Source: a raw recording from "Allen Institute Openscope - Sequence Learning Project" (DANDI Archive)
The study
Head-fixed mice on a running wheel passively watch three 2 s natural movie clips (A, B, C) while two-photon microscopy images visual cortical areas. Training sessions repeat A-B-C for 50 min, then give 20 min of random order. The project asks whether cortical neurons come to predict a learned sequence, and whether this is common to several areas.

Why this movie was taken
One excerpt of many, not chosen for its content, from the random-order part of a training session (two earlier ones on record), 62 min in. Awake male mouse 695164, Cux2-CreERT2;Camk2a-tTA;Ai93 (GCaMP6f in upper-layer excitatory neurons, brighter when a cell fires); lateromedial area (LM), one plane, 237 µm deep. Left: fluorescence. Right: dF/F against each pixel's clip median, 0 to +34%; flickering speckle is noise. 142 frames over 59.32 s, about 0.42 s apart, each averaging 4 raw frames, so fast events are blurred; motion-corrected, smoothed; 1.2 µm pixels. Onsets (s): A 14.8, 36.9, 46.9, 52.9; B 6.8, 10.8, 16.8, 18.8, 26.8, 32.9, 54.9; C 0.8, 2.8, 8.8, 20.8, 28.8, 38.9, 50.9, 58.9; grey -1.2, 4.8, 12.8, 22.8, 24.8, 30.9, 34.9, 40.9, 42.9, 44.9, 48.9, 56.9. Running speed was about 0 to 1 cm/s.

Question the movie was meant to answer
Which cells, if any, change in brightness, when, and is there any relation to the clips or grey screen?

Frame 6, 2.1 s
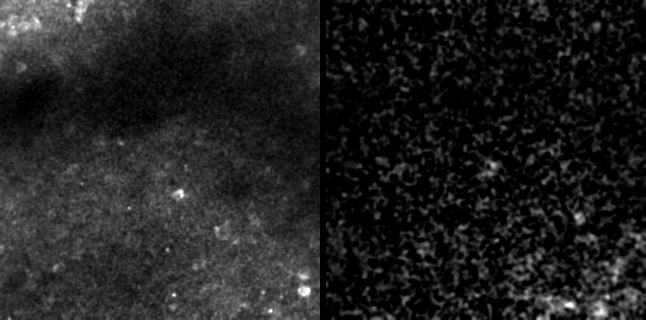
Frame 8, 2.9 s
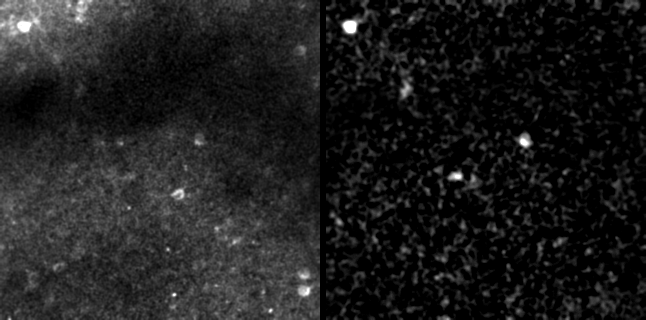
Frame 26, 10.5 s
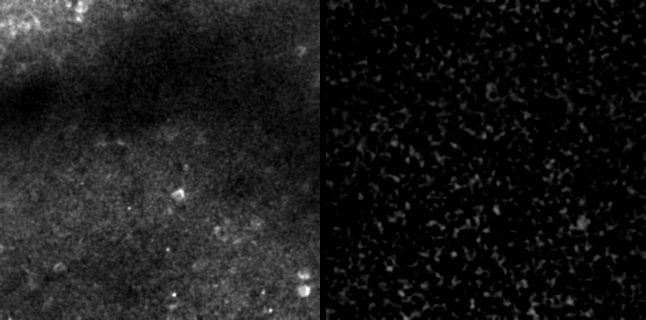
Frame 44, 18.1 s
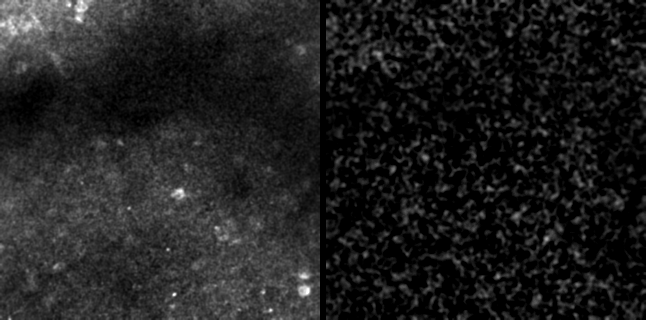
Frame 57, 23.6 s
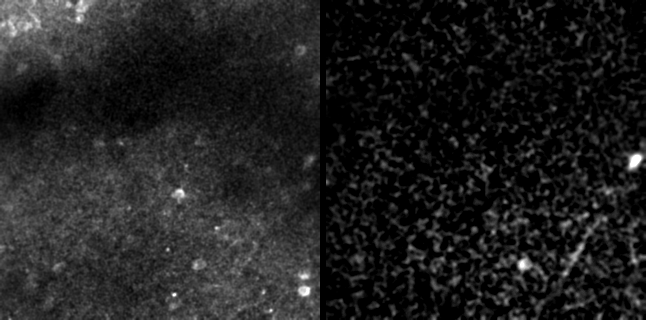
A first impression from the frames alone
A late-C site or pair of sites, active 1.1 to 1.5 s into the clip. Seen: matched by eye across the sheets, a small body lights at about the same place at 2.1, 10.1 and 21.9 s, which are 1.3, 1.3 and 1.1 s into C, with a faint, slightly displaced patch at 40.4 s (1.5 s into C). A second body just below it lights at 21.9 to 22.3, 30.3 and 52.2 s, which are 1.1 to 1.5 s into C. The notes did not connect the 2.1 s spot with later ones, or mention 10.1 s. Inference: these may respond to a later passage of C than the lower-left soma, so the visible cells would mark different moments of one clip. Not every frame is on the sheets, and the exact positions of some nearby B and grey events (19.8, 34.5 and 45.9 s) need checking.

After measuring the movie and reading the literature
Two neighbouring spots flash late in one clip
In one minute of recording from one mouse, two small neighbouring bodies in visual cortex each flashed clearly on three of seven showings of the same movie clip, about 1.1 to 1.5 seconds in, but this was not clearly seen in either of two recordings from earlier days.

First, what is missing: the late-C response is not clearly repeated in either of two earlier movies of this mouse, and the decisive tests (session-long averages at full frame rate, eye position) cannot be run here. What follows concerns two bodies in one minute from one animal.

Neurons in visual cortex often fire only at particular moments of a film, and not on every showing. The first reader suspected this of two small bodies in lower-right LM. Separate background-corrected traces agree. The upper body, ring-shaped in raw fluorescence, brightens 16 to 21% on three of seven complete showings of C. The lower, about 33 µm away, brightens 29 to 57% at its peaks on three. One showing is shared. All these events fall 1.1 to 1.5 s into C. None of 23 A, B or grey showings has an event above z 5, whatever neuropil correction is used, though the lower body rises weakly once in grey (z 3.2 to 4.1 with partial or no correction).

The events repeat in place within about two pixels, with in-plane shifts at most 0.2 pixel. The patch at 40.4 s is a third body, and the uncertain B and grey events are other neighbours. A process of the right-edge cell crosses the lower body, but each lights without the other. The largest event, at 52.2 s, is the least secure: the process is lit and the frame matches the median image poorly.

Luck could nearly explain either body alone (P 0.06 to 0.07). It explains both less well: P 0.005, or 0.018 without the doubtful event. Across the field, four of fifteen repeatedly active sites lock to one stimulus and half-second, against 0.3 expected; all prefer C, two of them early in the clip. Different sites marking different parts of C is therefore reasonable for this excerpt.

On day 136, in the matched field, the upper body's largest value is at C+1.27 s but below threshold (P 0.055) and the lower ignores C. Day 139 shows neither, with poorer matching. Events of the present size would have been detectable, and an early-C site was recovered both days. Drift, depth or learning could explain this.

Averaging four raw frames limits timing to about 0.4 s and blurs amplitudes but does not create stimulus locking; median-baseline scaling does not favour C. Excerpting matters more: seven showings cannot fix reliability, and the sites were chosen from the same data.

The nearest paper opened, PMC8397750, shows sparse, time-precise, unstable movie episodes in V1. The dataset record reports no cell-level result. What is new is only this LM instance; the driving feature remains untested.

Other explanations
1. Chance alignment selected after the fact: about 15-20%. For: each body alone P 0.06-0.07; no repeat in 2 movies. Against: field-wide P<0.001, pair P about 0.01.
2. Low is the right-edge cell's process, not a body: about 10%; U under 5%. For: at f125 process and edge soma are lit with Low, the edge soma also rises weakly at f54 and f73 (12%, 7%). Against: process lit without the body (f57), body without process (f54, f73); U and Low fire separately on 4 of 5 showings.
3. Motion, focus, neuropil or display: under 5% overall, higher for f125 (image match z -3.1). Neuropil is modestly raised at some event frames (up to 3.4%, against 16-57% in the bodies), but the events survive every coefficient.
4. Eye movement or arousal locked to C: about 10%. Not testable; no pupil or eye data. The mouse was nearly still, so running is unlikely.
5. Anticipation of the clip that follows C in the trained cycle: about 3%. Not testable here.

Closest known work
Nearest: PMC8397750 (opened, passages read): mouse V1 L2/3 excitatory cells answer a repeated natural movie with sparse episodes, precise in time, variable across trials and unstable in gain across weeks. Same: brief, time-locked, unreliable events. Differs: V1, 30 s clip, GCaMP6s, 30 trials a session.
PMC8397766 (opened, passages read): V1 movie responses gain and lose peaks across sessions. Same: possible day-to-day change. Differs: V1, longer series.
PMC10619982 (opened, passages read): nearly all LGN, V1 and AM-PM neurons have movie-fields lasting 0.02 to 20 s. Same: firing in specific movie segments. Differs: spikes, and not LM.
PMC10849505 (not opened; abstract opening seen): V1 L2/3 activity in multi-day sequence learning; bears only on the anticipation rival.
Left as new: only this instance, two bodies in LM with this clip.

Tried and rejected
The 40.4 s patch as a repeat of U: a third body. Events at 19.8, 34.5 and 45.9 s as counter-examples: separate structures. Low as only a process: unlikely. A general late-C surge: absent. Hand-over from U early to Low later, and repeat suppression at the C-after-C showing: suggested by order but n too small. Aligned-average P for U and Low in the main movie (0 of 2000): not used, because sites and window came from the same data. The pre-training movie at a z 6 threshold has no phase-locked sites and at z 5 is not above chance (P 0.12), so field-wide locking is not found in every session.

